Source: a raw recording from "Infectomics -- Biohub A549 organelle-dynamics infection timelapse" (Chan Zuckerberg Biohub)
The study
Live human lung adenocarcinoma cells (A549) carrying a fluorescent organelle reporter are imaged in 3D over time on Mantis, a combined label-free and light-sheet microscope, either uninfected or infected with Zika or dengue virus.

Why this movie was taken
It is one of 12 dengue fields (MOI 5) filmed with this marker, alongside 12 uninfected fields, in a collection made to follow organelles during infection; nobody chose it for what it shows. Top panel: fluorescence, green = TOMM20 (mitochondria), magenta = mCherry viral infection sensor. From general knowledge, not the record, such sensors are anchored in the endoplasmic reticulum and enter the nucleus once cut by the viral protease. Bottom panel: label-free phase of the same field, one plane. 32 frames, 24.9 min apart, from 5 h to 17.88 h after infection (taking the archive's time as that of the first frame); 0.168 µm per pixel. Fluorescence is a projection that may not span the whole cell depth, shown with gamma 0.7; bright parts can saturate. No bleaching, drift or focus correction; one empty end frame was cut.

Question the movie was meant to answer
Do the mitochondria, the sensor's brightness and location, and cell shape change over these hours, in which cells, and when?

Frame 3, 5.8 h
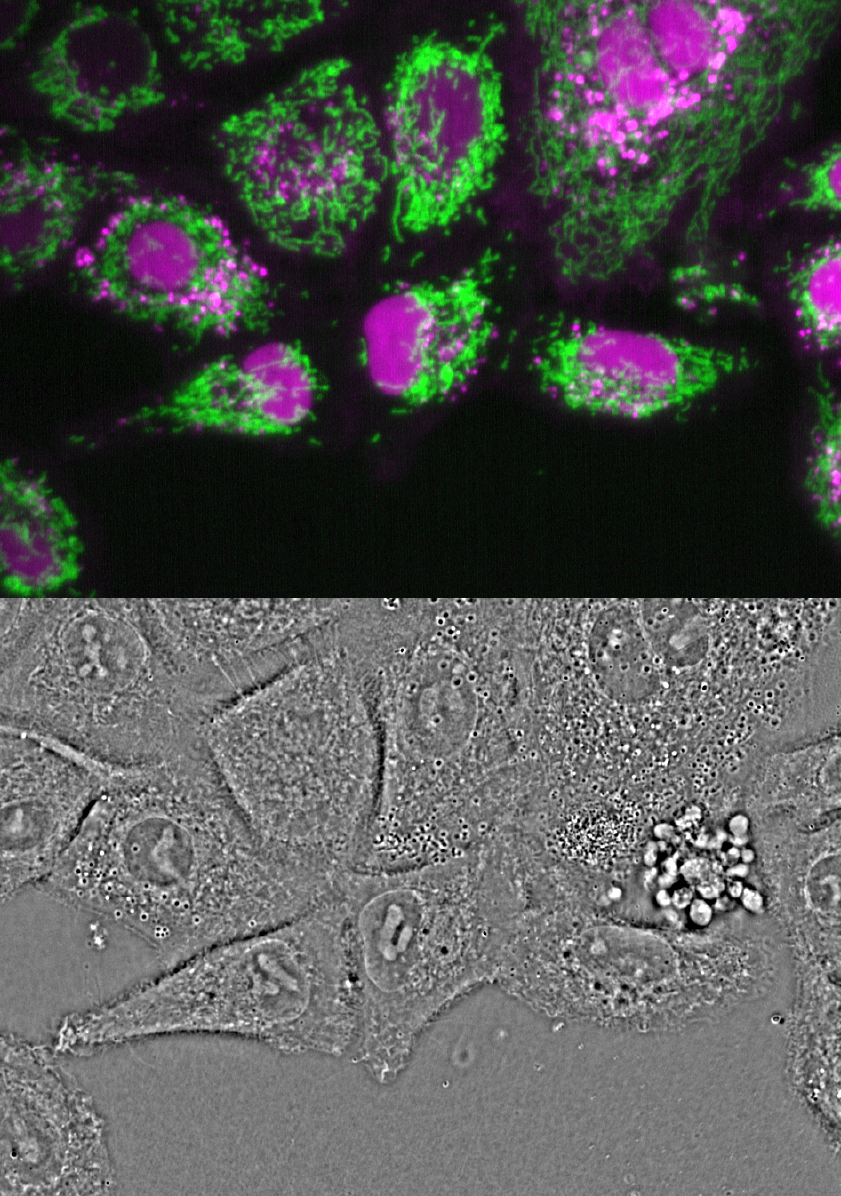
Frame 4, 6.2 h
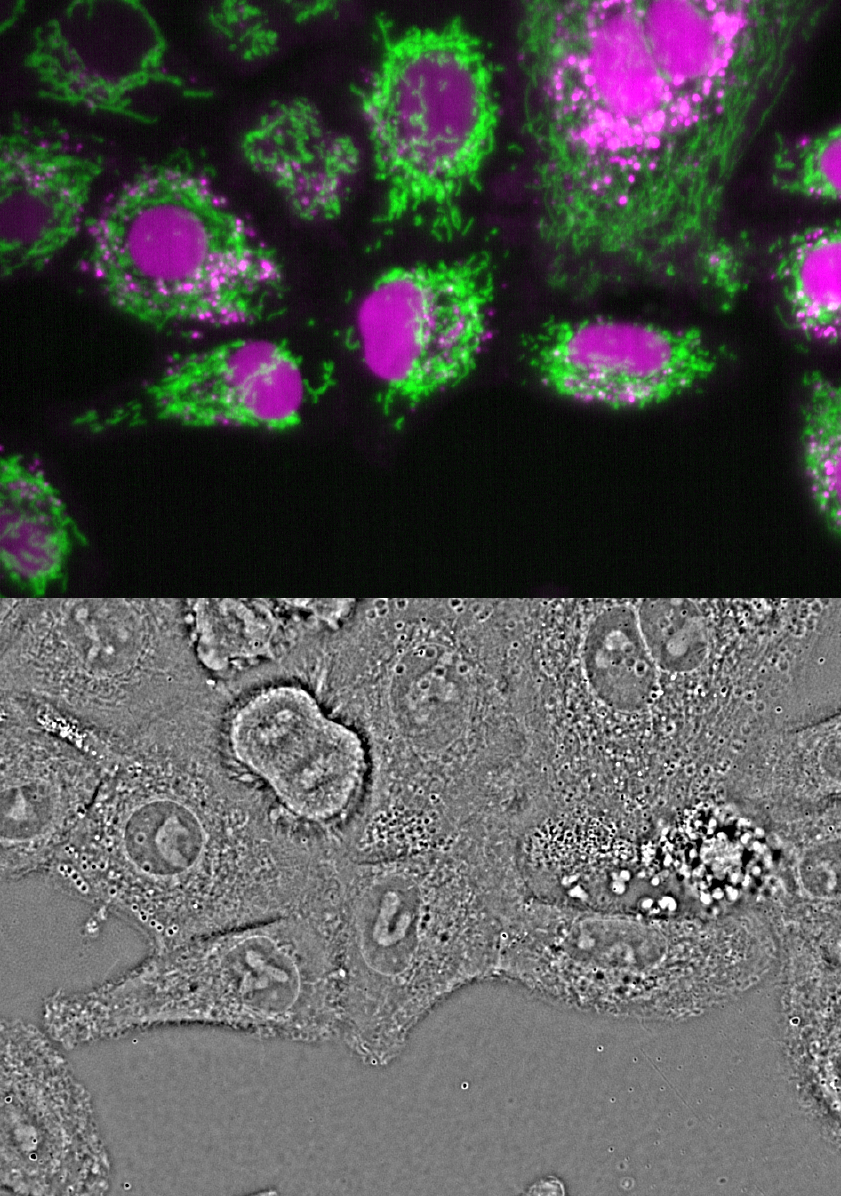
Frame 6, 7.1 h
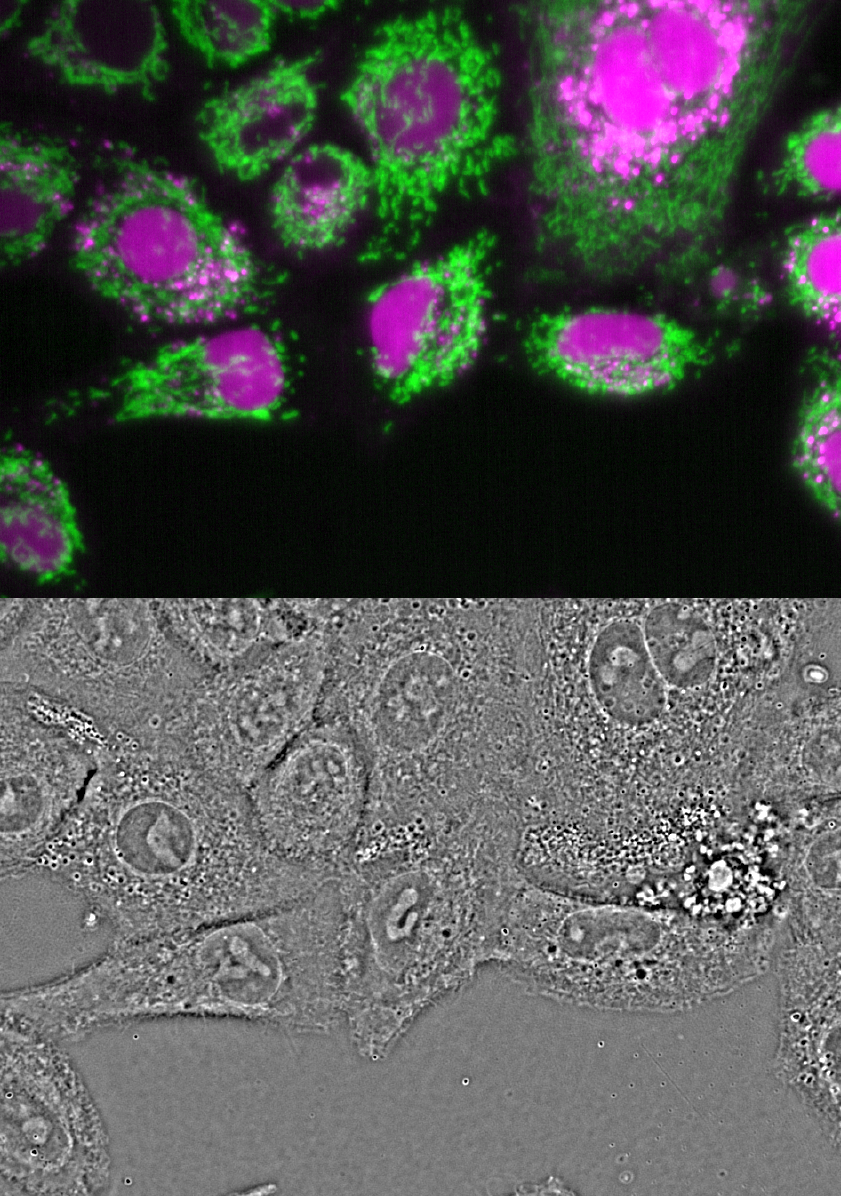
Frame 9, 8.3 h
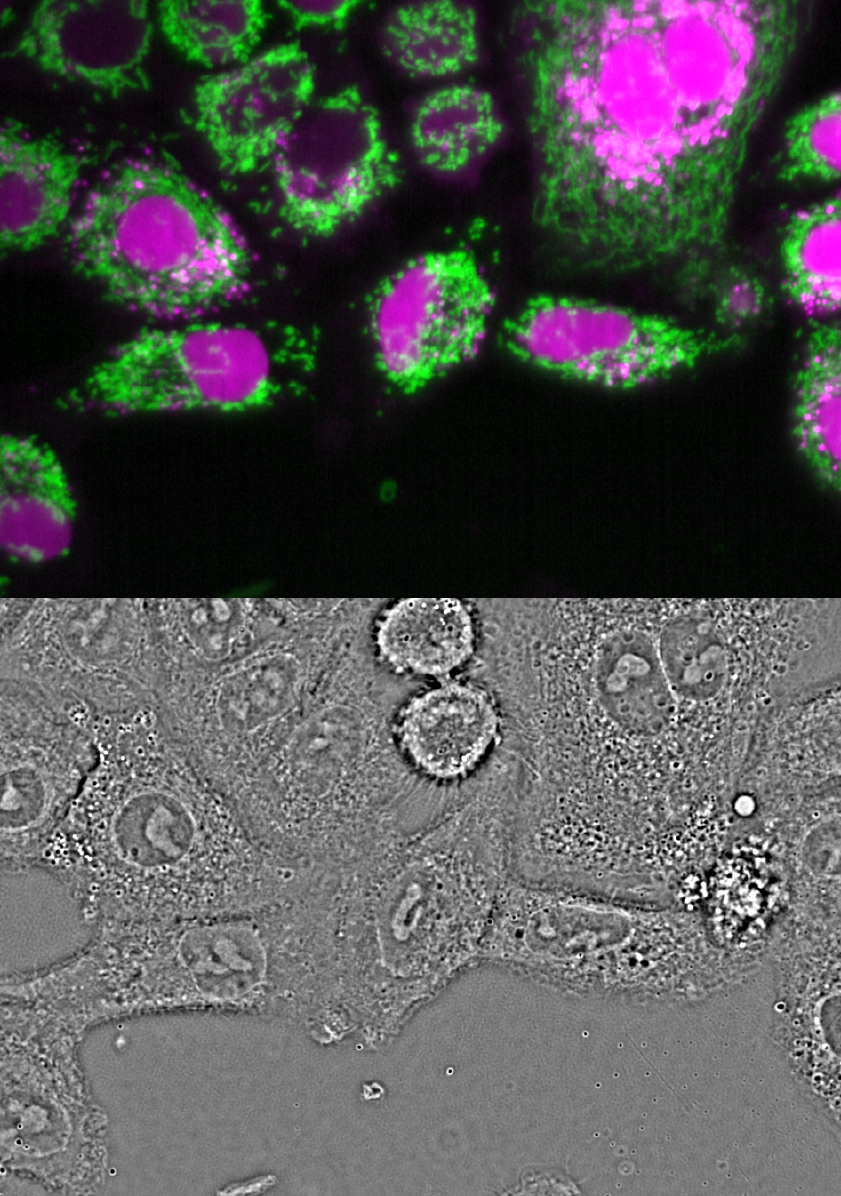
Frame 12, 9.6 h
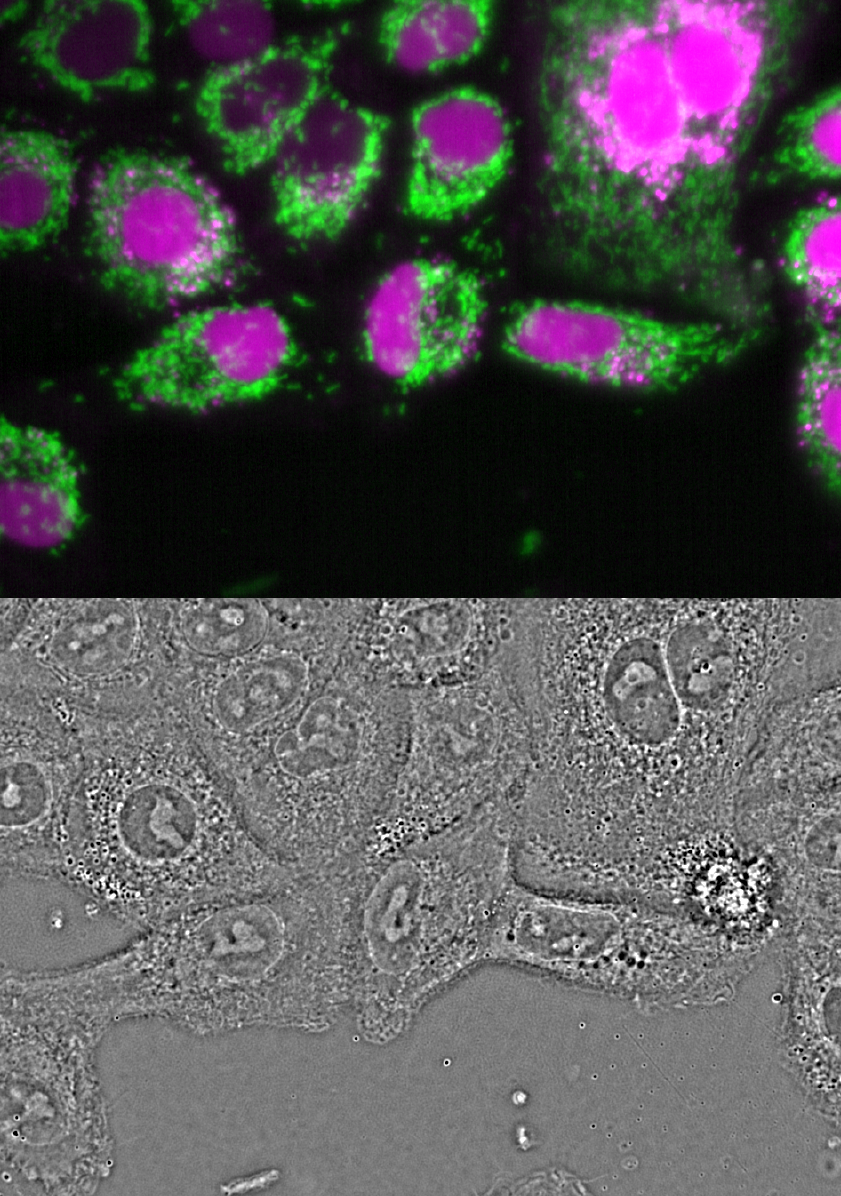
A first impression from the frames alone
A corpse waits about 8 h at the cell border, rounds up, then is carried slowly to the nucleus and loses its form. Seen: the cell blebs at 5.8 h and its debris stays compact at the border until about 13 h. It becomes a smooth sphere at 13.3-13.7 h and only then moves inward, about 12 µm in 1.7 h. It rests against the lower nucleus at 16.2 h and turns into a flat granular patch by 17.9 h. Inference: rounding just before departure is what sealing into a phagosome followed by transport and digestion would look like, so an infected epithelial cell probably cleared a probably infected neighbour. The net speed, near 0.1 µm/min, is far below that of unhindered dynein runs. Slow actin flow dragging a corpse on the upper surface, or a large phagosome held back by the cytoskeleton, therefore remains possible. TOMM20-marked mitochondria run beneath without a hole, and no enclosing membrane is resolved.

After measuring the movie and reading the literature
Dead cell slowly moves to a neighbour's nucleus
In one case, a dead cell's remains waited for hours at the edge of a giant neighbouring cell, became a ball, moved over about two hours to the neighbour's nucleus and lost their outline; the neighbour may have eaten them or only carried them on its upper surface, and these images cannot tell which.

Whether this corpse was ever inside its neighbour cannot be decided here. That needs its height relative to the upper membrane; a projection and a single phase plane do not give it, and the one proxy, a hole in the mitochondria beneath, was negative.

When a cell dies in an epithelial sheet without macrophages, neighbours may eat it. In this dengue field one edge cell beside a very large binucleate cell is intact at 5.4 h and blebbing at 5.8 h. Its remains contract at the border, grow a rim, draw in a last tail of fragments and form a smooth sphere at 13.7-14.1 h. The sphere then travels: its distance from the host's nucleolus falls from 28.6 to 14.1 µm between 14.5 and 16.2 h, at 0.13-0.18 µm/min, and then stays flat. The rim breaks there, leaving a granular patch. The first reader's description holds, except that slow creep begins at 12-13 h, before rounding is complete.

The travel is not drift. It is measured against the host nucleus, and host texture shifts a few pixels per frame while the corpse moves 14-32.

Engulfment explains the directed run, the stop at the nucleus and the breakdown; I give it 48%. Carriage on the upper surface explains the slow speed, the intact mitochondria and the defocus-like rings; I give it 42%. Several measurements went against engulfment or failed to help. Phase contrast fluctuates and overlaps that of three static corpses. The red glow rises again before it disappears. In another well a corpse that looks external is displaced at a comparable speed beside a moving cell. The final loss of form could be the corpse leaving the imaged plane.

Rounding is not a sign of sealing: two of three static corpses measured in this well also became smooth and stayed put for the 2.1-2.5 h left. They died late, so they cannot show whether corpses travel after a 7-8 h wait.

The whole sequence was seen in one corpse and in none of five other movies. One other dengue field has a ringed body that breaks into granules beside a nucleus, without the run. Infection cannot be linked: the sensor is nuclear in most cells at 5 h, and the two uninfected fields showed no corpse in sampled frames.

Nearest in print is engulfment of Salmonella-infected gut cells by epithelial neighbours; dead-cell uptake by many tissue cell lines and nucleus-directed transport of large phagosomes, at 2.3 µm/min, are also known. What remains new is the timing of a single event, if it was inside.

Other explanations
1. Corpse outside, carried on the upper surface by actin flow or by contact with a moving neighbour (about 42%). For: slow speed, intact mitochondria beneath, defocus-like rings; and in A2_002001 a corpse that looks external is displaced by roughly 10 µm or more over frames 30-33, by eye, beside a moving cell, a comparable speed. Loss of form could then be the corpse leaving the single phase plane. Against: three B4 corpses stayed put, though followed for too short a time; host texture here does not move with the corpse, though that samples organelles and not the surface.
2. Secondary necrosis with no host role (about 8%). It fits rounding and fading, not the directed run.
3. Host migration or stage drift (<2%). Excluded by the nucleolus reference and host texture.
4. Entosis of a live cell (<1%). The cell blebs and fragments first.
5. Infection-specific clearance: untestable. The sensor is nuclear in most cells from 5 h and control fields had no corpse in sampled frames.

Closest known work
Nearest: PMC10837083 (passages read): neighbouring gut epithelial cells engulf Salmonella-infected enterocytes, with efferosome maturation. Same: epithelial clearance of a neighbour in an infected culture. Differs: bacterium, gut, mostly fixed imaging in the passages read.
PMC5719076 (passages read): 3 µm phagosomes move persistently to the nucleus, dynein-dependent, 2.3 µm/min. Same: large cargo, inward run. Differs: macrophages, particles, more than 10 times faster.
PMC6695441 (passages read): all 21 normal tissue cell lines tested engulf whole dead cells; host nucleus becomes a crescent. Differs: no virus; no clear crescent here.
PMC5158079 (passages read): MDCK cells engulf extruded apoptotic cells with bacteria into phagosomes that become lysosomal. Differs: polarised sheet, bacteria.
PMC7448217 (passages read): airway epithelial cells take up apoptotic cells, flow cytometry.
PMC10356898 (abstract only): RPE1 efferocytosis.
Left as new: only the timing of one event (long wait, run at 0.13-0.18 µm/min), and only if the corpse was inside.

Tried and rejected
Whole-field drift was noisy early, so distances use the tracked nucleolus.
Automatic corpse area merged with granules and was not used.
Phase SD as a measure of softening: rejected, non-monotonic and overlapping static corpses.
Red glow as a measure of digestion: not usable. It rises again at frames 20-22, could leave the projection, and from frame 27 is swamped by host perinuclear signal.
Green hole test negative, but without a positive control (an internalised body known to make a hole), so it does not exclude internalisation.
Rounding as a sign of sealing: rejected.
Static corpses as a control for later travel: rejected, followed for too short a time.
Searches for dengue or Zika corpse clearance by epithelium, A549 uptake and label-free efferocytosis found no matching live case; 7 searches are not exhaustive.

